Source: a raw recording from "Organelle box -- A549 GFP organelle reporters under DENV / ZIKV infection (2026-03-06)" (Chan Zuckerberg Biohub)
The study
Live A549 human lung adenocarcinoma cells, each well carrying one GFP-tagged organelle marker (MAP4, TOMM70, VPS35, ATG101, ATP1B3 or PEX3), were imaged in 3D every 6 h on a spinning-disk confocal, in two uninfected wells, a Dengue-virus-infected well and a Zika-virus-infected well. The collection allows organelles and cell shape to be compared between conditions.

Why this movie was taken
It is one of 9 fields from the Zika well (D2) with this marker; nobody chose it for what it shows, and it may be uneventful. Left: GFP-tagged TOMM70, marking the mitochondrial outer membrane, as a maximum projection that may miss part of the cells' depth (gamma 0.7; the brightest parts can saturate). Right: label-free phase of the same field, one plane, reconstructed from brightfield. Scale 0.353 µm per pixel. There are only 4 frames, at 0, 6, 12 and 18 h after the first; filming began a few hours after virus was added, dose not given. No channel reports which cells are infected. Cells can move, divide or detach unseen between frames. Bleaching, drift and focus are uncorrected.

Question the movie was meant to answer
Do the mitochondrial signal and the shape, number or arrangement of the cells change over 18 h in a Zika-infected well, and if so, how?

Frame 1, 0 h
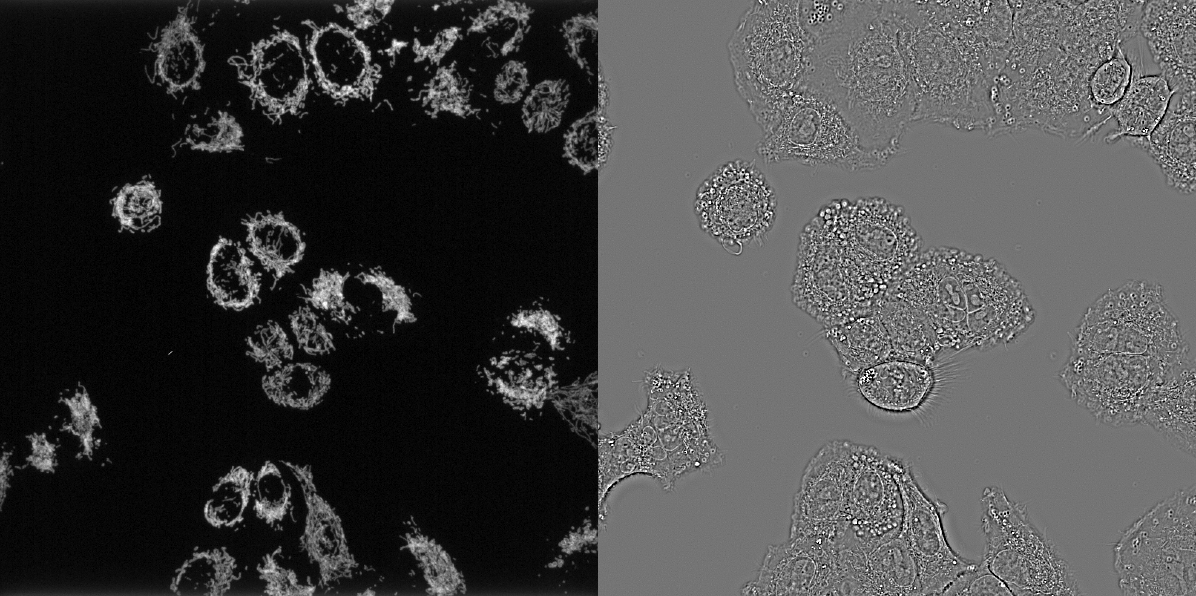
These A549 lung epithelial cells grow in flat islands with bare substrate between them. GFP-TOMM70, a receptor that helps bring proteins through the mitochondrial outer membrane, outlines each cell's mitochondria. These organelles continually fuse, divide and travel along microtubules while supplying ATP and serving as a platform for antiviral MAVS signalling. Zika virus replicates on ER membranes, which contact mitochondria; other studies report mitochondrial remodelling in flavivirus infection, fragmentation or elongation depending on virus and cell type. The series asks whether networks and cells change as infection could progress.

A few hours after virus addition, most cells are attached and spread, and their mitochondria form dense networks of mainly thread-like tubules encircling nuclei, with few reaching the thin cell margins. Fusion and transport therefore appear largely intact, although cells of the right island already hold many shorter pieces. In the central island, two mitochondrial masses flank a clear zone packed with smooth-outlined nuclei or nuclear lobes, which still contain nucleoli. The branched line between them in phase is where these envelopes, and perhaps a cell border, abut, so these are interphase cells with paired or lobed nuclei, either two neighbours or one multinucleate cell. A compact neighbour keeps fine retraction fibres, suggesting recent rounding or incomplete spreading, and an isolated round cell is rich in granules or vesicles. None of these features identifies infection, so this frame serves as an early reference rather than an uninfected baseline.

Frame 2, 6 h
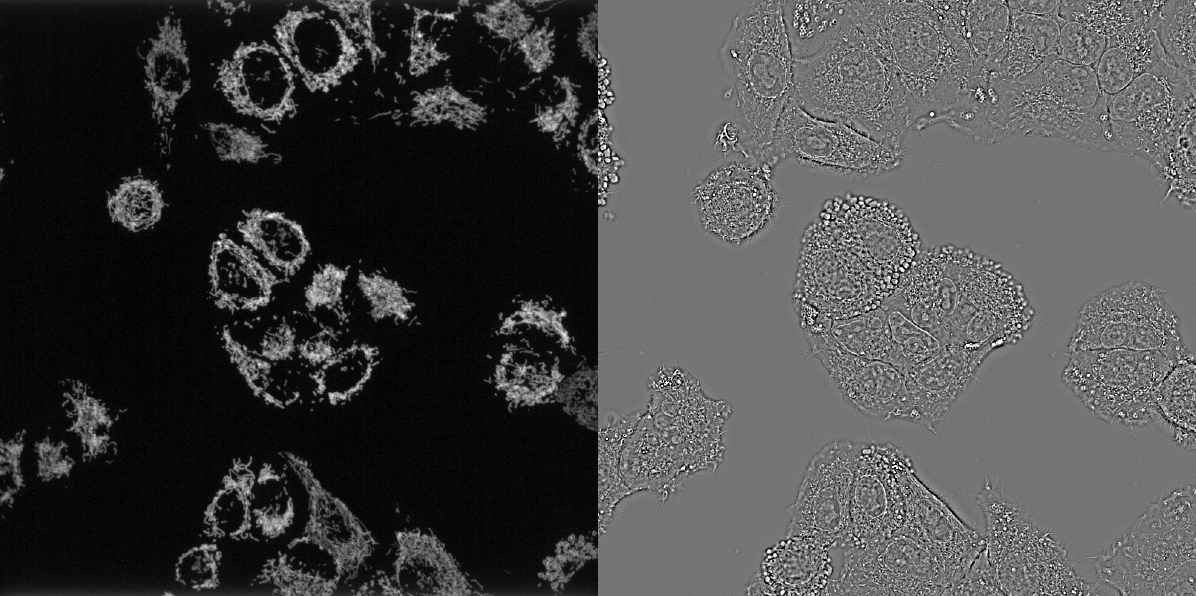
The cells are still growing and rearranging, with no widespread mitochondrial collapse. In the central island, the compact cell with retraction fibres is gone. Two flattened cells occupy its place, their mitochondria in arcs beside their nuclei, so it probably rounded for mitosis, divided unseen and its daughters respread. In the upper island, the small compact pair has also apparently flattened into the sheet, where thread-like mitochondria extend into thin cytoplasm, presumably along microtubules.

The two cells flanking the clear zone remain in interphase: several smooth nuclear outlines with nucleoli are still there, only shifted apart, so the narrower gap between their mitochondria reflects moving nuclei rather than mitotic exit.

Mitochondrial shortening is already under way locally. The lower cells of the central island have exchanged long separate tubules for finer networks with scattered short pieces; separate pieces per micrometre of mitochondrial length roughly double there but barely change across the whole field. Spreading after division could contribute, because mitochondria are normally split for mitosis. The two upper cells of that island remain heavily vesiculated at their margins, and some of their mitochondria look thicker. A granular cell in the lower island has become compact and rounded. Zika-induced remodelling or stress could contribute, but ordinary cell-to-cell variation could too.

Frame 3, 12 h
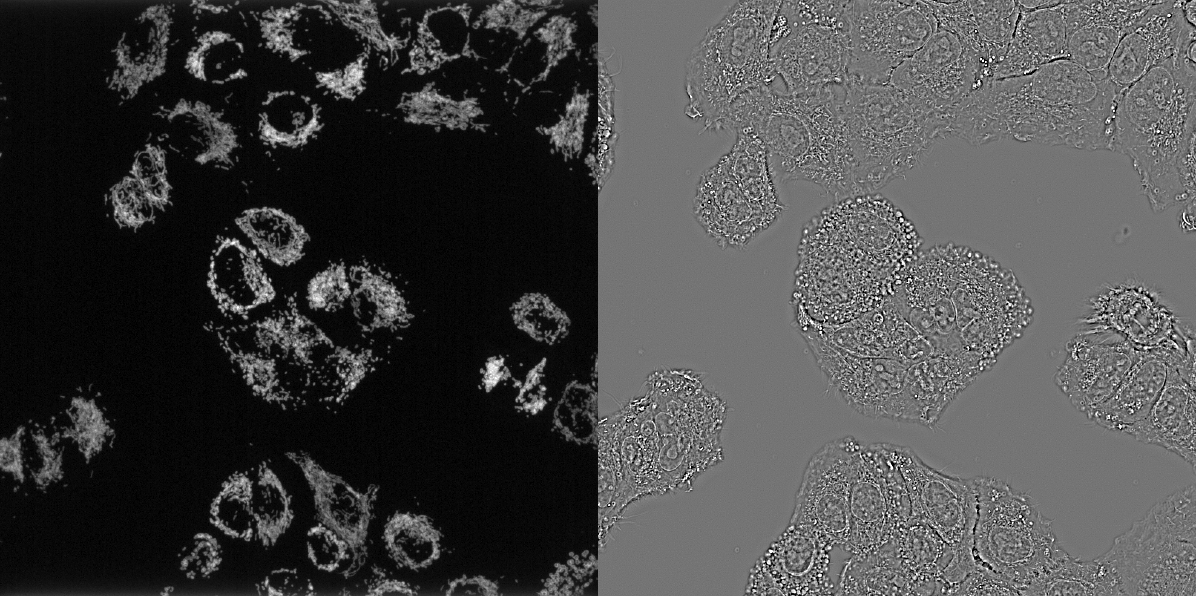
Mitochondrial networks in the central island have shifted further toward fragmentation: fission is probably outpacing fusion. The left cell of the vesiculated upper pair now holds beads and short rods around its nucleus, joining the lower cells, whose mitochondria were already short at 6 h and stay so. The pair's other cell keeps some threads, as do many upper-island cells, so this is not a field-wide switch. Zika infection could tip the balance by weakening fusion or promoting Drp1-driven fission; in infected neural stem cells and a glioblastoma line, mitochondria fragment and mitofusin 2 falls by 24 h (PMC7785723). Uninfected wells filmed on the same schedule show no comparable rise by 12 h, which makes routine light exposure a weaker explanation. Mitochondria remain abundant and the cells attached, so there is no sign of death here.

Proliferation probably continues. The formerly round isolated cell has become an elongated body with two nuclei and two thread-like mitochondrial baskets, suggesting an unseen division, although a cell joining from the nearby island could look the same. In the right island, two narrow neighbours with compact, bright mitochondrial clumps occupy the place of one large cell and may be its daughters. The cell above them has contracted, leaving retraction fibres. It already had a paired or folded nucleus at 6 h, so the thin line in its centre is more likely a nuclear fold than a chromosome plate, but mitotic rounding and stress both remain possible.

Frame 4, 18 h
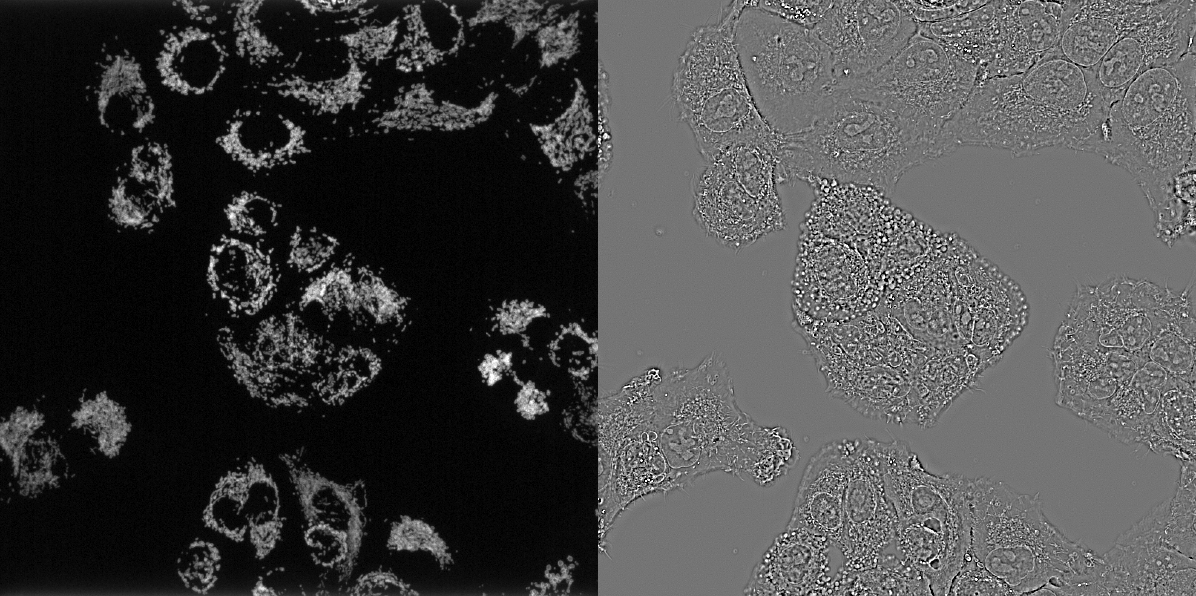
Mitochondrial fragmentation has spread beyond the central island. The isolated cell's two thread-like baskets are now mostly rods and short pieces, and the nearby perinuclear ring in the upper island has become beaded, consistent with fission continuing to exceed fusion. Across the field, separate pieces per micrometre of mitochondrial length are about 30% higher than at 0 h. Some cells in the upper and lower islands keep finer, denser networks, so the response remains uneven. Two other Zika fields fragment even more, whereas uninfected fields filmed on the same schedule stay nearly unchanged, so progressive infection is now a better explanation than routine imaging stress. A difference between wells cannot be excluded, and neither infection nor membrane potential is reported.

Cells still appear to be dividing. Two smaller mitochondrial groups occupy the place of the vesiculated pair's more thread-like cell, probably daughters of an unseen division, and their island has flattened into a more angular sheet. In the right island, the contracted cell has respread with one mitochondrial group and a paired or folded nucleus, as before it contracted, so it neither died nor clearly divided. In the lower island, a small round granular cell is now edged by two clear crescent spaces and hugged by its neighbour's mitochondria and cytoplasm; this may be one cell pushing into another. The left island extends a ruffled or blebbing edge with almost no mitochondria. Widespread detachment is absent, so mitochondrial remodelling precedes any obvious cell loss here.

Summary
A549 cells distribute mitochondria along microtubules and balance fusion against fission; GFP-TOMM70 shows the resulting outer-membrane networks. Zika replicates on ER that contacts these organelles, so infection could shift this balance, but infected cells are not identified here. At 0 h most cells held thread-like networks around their nuclei, though right-island cells already held shorter pieces. By 6 h two flattened cells occupied the place of a compact central-island cell, probably its daughters, and mitochondria in the lower part of that island had begun to shorten. At 12 h beads and short rods had reached one of the vesiculated upper cells, suggesting that fission was exceeding fusion. By 18 h short pieces also appeared in the formerly isolated cell or pair and in parts of the upper island, while other cells kept denser, finer networks. Cells continued to spread and rearrange, and several probable divisions occurred between frames. No widespread rounding, detachment or loss of mitochondrial signal accompanied the fragmentation.

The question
Yes for mitochondria. Separate pieces per micrometre of mitochondrial length rise steadily, by about 30% over 18 h, first and most strongly in the central island and unevenly elsewhere. Two other fields of the Zika well rise by about 60%, while three uninfected fields from two wells change by only −8 to +15%. The change therefore goes with the Zika well rather than with time or the shared filming schedule, and fits fragmentation seen in other Zika-infected cells (PMC7785723). It is not proof: infection is unmarked, fields of one well are not independent, and a difference between wells remains possible. Projection may also alter apparent tubule length.

Cells spread, islands become more angular, and probable daughters appear at 6, 12 and 18 h. Cell-covered area grows by about 27% here, 19 to 33% in the other Zika fields, and 37 to 50% in the uninfected ones. The mitochondria-covered area grows by 6 to 18% in Zika fields against 48 to 68% in uninfected ones. Growth therefore seems slower in the Zika well, although starting density differs and cells cross the field's edge.

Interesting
1. Several cells carry paired or lobed interphase nuclei from the first frame, most clearly between the central island's two mitochondrial masses. Because they are present at the start, they may reflect earlier failed divisions or A549 ploidy variation rather than infection. I am confident they are nuclei; DNA and membrane labels would show whether one or two cells are involved.

2. Two right-island cells keep compact, bright mitochondrial clumps at 12 and 18 h. Persistence for 6 h weakens the idea that they are simply new daughters still respreading; microtubule-dependent clustering or stress is possible. I am confident of the clumps, not the cause. Tubulin and membrane-potential dyes, with viral antigen staining, could separate these.

3. A small round lower-island cell is bordered at 18 h by clear crescent spaces and wrapped by its neighbour. This resembles early cell-in-cell invasion, but a cell squeezed between or lying over neighbours could look alike. Confidence is low; a membrane dye in 3D at shorter intervals would test it.

4. Central-island cells were heavily vesiculated at 0 h, and one later held strongly beaded mitochondria. Lipid droplets or endolysosomes could mark a distinct metabolic state preceding fragmentation, but similarly vesiculated cells also occur in uninfected fields, so vesicles alone do not indicate infection. Lipid and lysosome dyes, single-cell tracking and end-point Zika staining would test the link.

